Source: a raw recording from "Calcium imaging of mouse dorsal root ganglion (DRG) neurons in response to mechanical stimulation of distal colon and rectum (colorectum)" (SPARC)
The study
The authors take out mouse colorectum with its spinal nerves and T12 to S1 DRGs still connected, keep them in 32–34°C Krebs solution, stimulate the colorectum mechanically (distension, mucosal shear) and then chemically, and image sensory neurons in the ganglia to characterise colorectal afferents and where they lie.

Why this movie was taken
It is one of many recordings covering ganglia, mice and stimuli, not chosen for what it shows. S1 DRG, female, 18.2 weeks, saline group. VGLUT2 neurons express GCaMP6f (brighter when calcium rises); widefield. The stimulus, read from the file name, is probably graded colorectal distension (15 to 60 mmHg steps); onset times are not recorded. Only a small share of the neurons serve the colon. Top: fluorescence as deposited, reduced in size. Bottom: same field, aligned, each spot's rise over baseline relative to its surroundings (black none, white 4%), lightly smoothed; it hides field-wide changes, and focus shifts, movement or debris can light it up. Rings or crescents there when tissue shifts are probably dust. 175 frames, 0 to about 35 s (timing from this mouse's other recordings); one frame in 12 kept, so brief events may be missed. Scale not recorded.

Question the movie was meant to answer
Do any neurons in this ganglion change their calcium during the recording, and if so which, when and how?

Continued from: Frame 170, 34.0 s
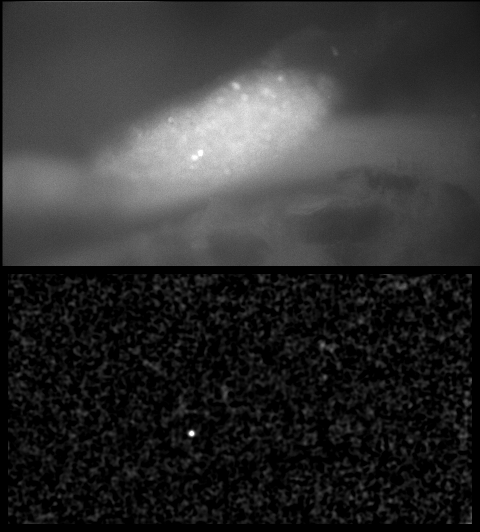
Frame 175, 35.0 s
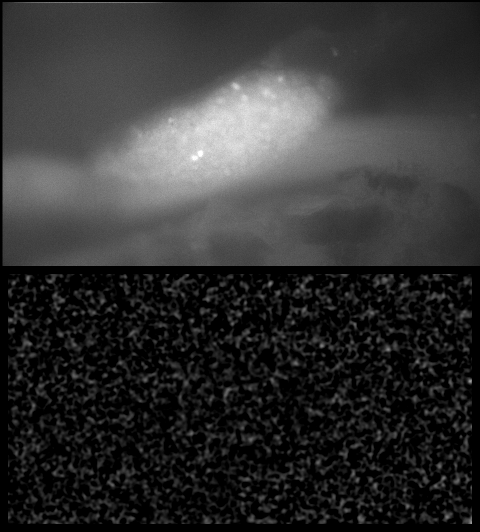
The neuron just below the bright central pair stops firing, or slows sharply, and clears its calcium, leaving no convincing response as the recording ends. Its signal shrinks steadily from 34.0 s to a faint dot at 34.8 s and is lost to view by 35.0 s, when its soma no longer stands out in the fluorescence. A smooth fall over about a second fits pumps and buffers removing calcium without fresh spikes, slowed by GCaMP6f's own decay. The last map is noisier, so the decline is more secure than the exact moment of loss, and some calcium may remain.

The small neighbour stays silent. The weaker lower-margin site is quiet to 34.8 s, and the noisy last frame cannot show whether it restarts. The faint patches near the upper margin look like residual tissue shift. The ganglion has lain near rest since 29.4 s, so this last decline is a pause in the neuron's own bursting and not the direct result of a distension ending; it has paused and rebounded before.

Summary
Sensory neurons in this S1 ganglion send one axon branch to the periphery and one to the spinal cord. Spikes reaching the soma open voltage-gated calcium channels, and GCaMP6f reports the resulting calcium until pumps and buffers clear it. The ganglion itself is displaced four times, for about five seconds each and farther each time, at roughly 4.8 to 9.8, 11.2 to 16.2, 17.8 to 22.7 and 24.3 to 29.3 s. Graded pressure steps pulling on the attached nerve would do this. A neuron just below the bright central pair fires small, brief transients at 8.6, 9.7 and 14.8 s. It bursts hard from 17.7 s as the third displacement begins, and keeps bursting, even in the gap between displacements. It is strongest from 25.7 to 29 s, then fires in separate bursts until 34 s. A small neighbour near the lower margin joins at 25.7 s, peaks near 28.8 s and fades to a trace by 31.8 s. A weaker site farther along that margin flickers from about 13 s, and is clearest around 22.5 s and from 25 to 31 s. The bright pair shows no transient.

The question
The movie answers this largely. Yes: at least two neurons change their calcium, the cell just below the central pair and its small neighbour, each with a soma that stands out in the fluorescence at its peak. The weaker lower-margin site is very probably a third, deeper neuron, because the same spot is active repeatedly here and in another recording of this ganglion. The upper-margin signal (about 5 to 17 s) is doubtful, since neighbouring bright cells dim with it at 17.8 s. Pressure is not recorded, but the displacement steps match the 5-second distension steps used in this preparation (PMC6513768) and recur in another distension recording of this ganglion. In that recording the main neuron is silent before the first step, then fires mostly during the steps. It is therefore probably a distension-sensitive afferent. The neighbour's link is weaker: it fires here only from the largest displacement, but in the other recording it does not follow the steps. Both cells also fire during the mucosal-shear recording, so spontaneous firing or other inputs are not excluded. The 4% ceiling and sparse sampling leave burst number and size uncertain.

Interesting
1. The main neuron's response grows with the displacement: brief events in the first two, strong bursting in the third, sustained calcium in the fourth. This could be graded coding of pressure, sensitisation by repeated stretch, or spontaneous bursting that happened to build up. I am confident of the order and fairly confident of the link to distension. It also fires between steps and for five seconds after the last, which suggests after-discharge or background firing. Full-rate imaging with recorded pressure, steps in random order, and cutting the colorectal nerve supply would separate these.

2. The small neighbour joins only during the largest displacement, and over a second after it starts. A high threshold, slow recruitment, coupling through satellite glia or coincidence could explain this; in mice, colonic inflammation increases gap-junction coupling among satellite glia (PMC4602093), but this is a saline animal. My confidence in any of these is low. Repeated pressure steps with and without gap-junction block, plus retrograde labelling from the colon, would test it.

3. The convincing responders are inconspicuous at rest, whereas the very bright pair stays steady. The pair may have high indicator expression, saturated GCaMP or poor health, or may simply serve another target. I am fairly sure of the contrast, unsure of its cause. High-potassium depolarisation, a viability dye and ratiometric calcium measurement would help.

